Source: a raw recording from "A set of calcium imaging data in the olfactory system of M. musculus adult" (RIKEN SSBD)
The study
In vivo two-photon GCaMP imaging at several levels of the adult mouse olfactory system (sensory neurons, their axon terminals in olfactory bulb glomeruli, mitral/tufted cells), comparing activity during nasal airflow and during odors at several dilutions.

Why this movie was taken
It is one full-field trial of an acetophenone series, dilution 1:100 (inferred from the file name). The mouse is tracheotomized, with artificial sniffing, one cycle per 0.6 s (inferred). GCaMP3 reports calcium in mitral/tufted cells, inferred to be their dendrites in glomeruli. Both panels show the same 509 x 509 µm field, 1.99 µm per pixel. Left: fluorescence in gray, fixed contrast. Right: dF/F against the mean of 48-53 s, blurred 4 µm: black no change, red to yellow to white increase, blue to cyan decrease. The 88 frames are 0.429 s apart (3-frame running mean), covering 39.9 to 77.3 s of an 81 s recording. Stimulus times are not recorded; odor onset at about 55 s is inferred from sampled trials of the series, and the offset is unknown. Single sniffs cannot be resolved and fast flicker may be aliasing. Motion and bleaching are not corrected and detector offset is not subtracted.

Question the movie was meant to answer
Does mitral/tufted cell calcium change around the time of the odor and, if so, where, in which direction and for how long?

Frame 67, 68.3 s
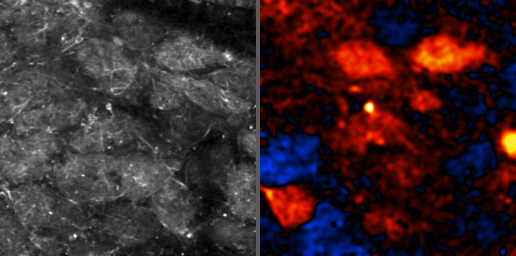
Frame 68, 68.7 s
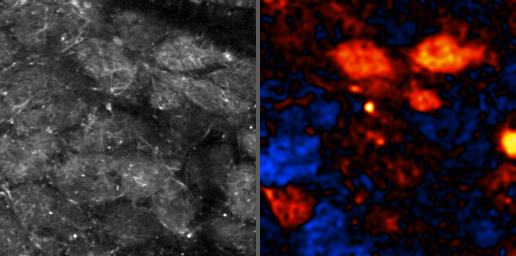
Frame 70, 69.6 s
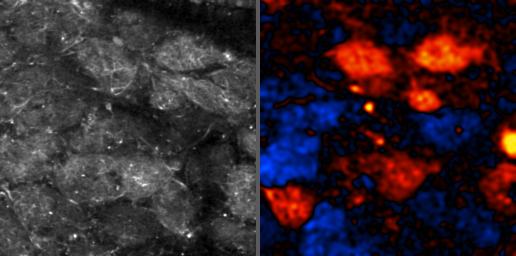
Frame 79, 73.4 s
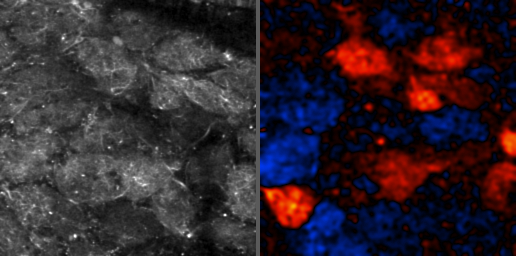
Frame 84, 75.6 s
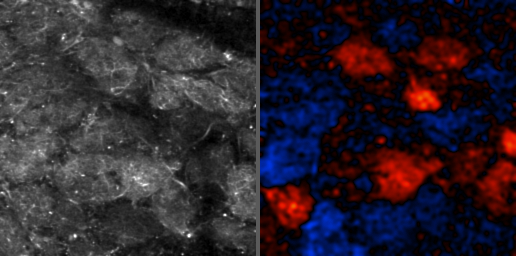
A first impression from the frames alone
A glomerulus almost silent to odor becomes active only after the odor response ends, builds for about 4 s and stays active to the end. The frames show this tuft rising only weakly (under 20%) while its neighbours rise strongly. It begins to rise at 68.3 s, is highest near 72 s (about 38% in the notes) and is still raised at 77.3 s, when the oval and rounder glomeruli have faded. Such slow growth is longer than GCaMP3 kinetics or the 3-frame averaging can explain. Inference: its sensory input may have been held down by inhibition, antagonism or depolarisation block during the odor and then released. Alternatively, acetophenone at falling concentration, or a metabolite of it, may excite this receptor best. The second idea predicts activity at weaker dilutions and is not raised in the notes.

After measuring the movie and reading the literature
A glomerulus that activates when odor response ends
In three of three same-dose acetophenone trials in one mouse, one small olfactory bulb glomerulus stayed nearly flat while its neighbours responded, then brightened as they switched off and stayed bright for at least nine seconds; why is untested.

Olfactory bulb glomeruli usually brighten when an odor arrives and fade when it leaves. One small glomerulus here does the reverse, in three of three trials. The cause is untested: weaker dilutions, blank air and recordings of its sensory axons were not available, and odor timing is itself inferred from the neighbours.

What is seen. Beside a large fibre-rich glomerulus lies a tuft about 60 µm across. Late in the odor period it averages 2-3% above baseline, while the neighbour is near 50%. As the neighbour falls, the tuft climbs to 45-48%, and it is still at 21-28% when the clip ends. An outline drawn from two trials finds the same response in the third, each way round. The traces correlate at 0.97-0.98. Image shift, focus and scatter do not explain it, and a three-frame average cannot create an elevation lasting nine seconds.

What needs correcting. The rise takes about two seconds and then levels off, rather than building for four. Much of that slowness is within what averaging and a sub-second indicator rise would produce, so the first reader's kinetic argument fails for the rise; it holds for the long persistence. The tuft is not wholly silent: a tiny spot in it responds at odor onset. It is not unique, since two other regions also gain after the odor, and the round glomerulus has not faded.

What is inferred. Release from inhibition is the leading reading, at 43%, because the rise begins as neighbours switch off and a nearby patch dips and rebounds in all three trials. But the field as a whole speaks against a simple rule: of 7, 9 and 9 tiles clearly suppressed during odor, none rose afterwards. Nor is the tuft clearly suppressed; it looks negative only if more than about a tenth of the surrounding light leaks in. Odor lingering at falling concentration, acting on a sensitive glomerulus that was held down at full dose, is almost as likely (40%) and explains the slow decay better. The two may act together.

Place in the literature. OFF responses in mouse mitral/tufted glomeruli, with acetophenone in the odor set and lasting many seconds, are already reported (PMC13066794). OFF signals were earlier found in 2% of responding glomerular regions (PMC3578271), and non-monotonic dose responses are known (PMC11908152). The probable source paper could not be read. What remains new is one repeatable example in a tracheotomized mouse. If sniffing was artificial, as inferred, sniff bursts, which can mimic offset responses in awake mice (PMC3610170), are unlikely. Nothing wider than one glomerulus, one mouse and one dose is claimed.

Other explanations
1. Falling odor: residual acetophenone clearing from the nose drives a sensitive glomerulus that is blocked, antagonised or inhibited at full dose. About 40%. For: slow decay; a right-edge glomerulus active during odor stays up afterwards (1.71 at 69.1 s, 0.51 after 75.5 s); published non-monotonic mitral/tufted dose responses. Against: no clear transient as odor rises in the core outside the 5 px spot, although 0.43 s frames could miss one; clearance was not measured. Includes depolarisation block or antagonism in sensory neurons, untestable here, and can coexist with release from inhibition.
2. Offset-locked airflow or valve change: about 10%. No airflow, valve or blank-air record. Against: only 12-15 of 333-336 tiles (about 4%) show post-odor signal above odor signal.
3. Other network or intrinsic persistence, or an interneuron or tufted-cell tuft rather than a whole glomerulus: about 5%; cell identity is inferred.
4. Motion, focus, bleaching, normalisation, region choice: about 2%.
Rejected: scatter from neighbours as the source of the late rise (surround 0.02-0.14 when tuft is 0.6-0.75); indicator decay alone, since the adjacent glomerulus falls in 1.2-1.6 s.

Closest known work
Nearest: PMC13066794 (opened in passages): two-photon GCaMP6f of mouse mitral/tufted glomerular dendrites, acetophenone among the odors; nearly exclusive ON and OFF ensembles, OFF responses lasting many seconds. Same: cell class, compartment, odor, phenomenon. Differs: awake, freely breathing, 5 s odor, population analysis. Left as new: only a repeatable single-glomerulus example in a tracheotomized mouse, with inferred artificial sniffing.
PMC3578271 (opened in passages): OFF responses tied to odor offset; 2% of 91 responding glomerular regions were OFF; rebound after inhibition in 4 of 7 neurons. Differs: synthetic dyes, mixed cells, transient responses to 2 s pulses.
PMC11908152 (opened in passages): non-monotonic mitral/tufted dose responses, attributed to inhibition. Differs: amplitudes taken during odor; OFF responses not found in passages read.
PMC8127944 (opened in passages): cites rebound in tufted cells after inhibition.
PMC3610170 (opened in passages): sniff bursts can mimic offset responses in awake mice.
PMC8059884 (opened in passages): glutamate increases that return slowly after offset.
PMC7335155 (search opening only): antagonism between odors in sensory neurons.

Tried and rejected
Region drawn on its own response: held-out test passes. Colour scaling: both panels agree in shape. 3-frame averaging: it blurs a step to 1.0 s, so it cannot create a 9 s elevation but does undercut the slow-build argument. Excerpting: the clip ends at 77.3 s of 81 s, so the return to baseline is not seen; the 48-53 s baseline is stable and no pixel moves more than 15% between epochs before odor in the trial mean. Drift, focus, splicing: none found. 'Rebound follows suppression' as a field-wide rule: failed, 0 of 7, 0 of 9 and 0 of 9 suppressed tiles rose. Uniqueness: rejected; three regions exceed their odor signal afterwards in the trial mean, the tuft (0.11 to 0.56), oval (0.20 to 0.46) and (113,83) (0.00 to 0.20). The first draft rated release from inhibition at 55%; the tile count lowered it.

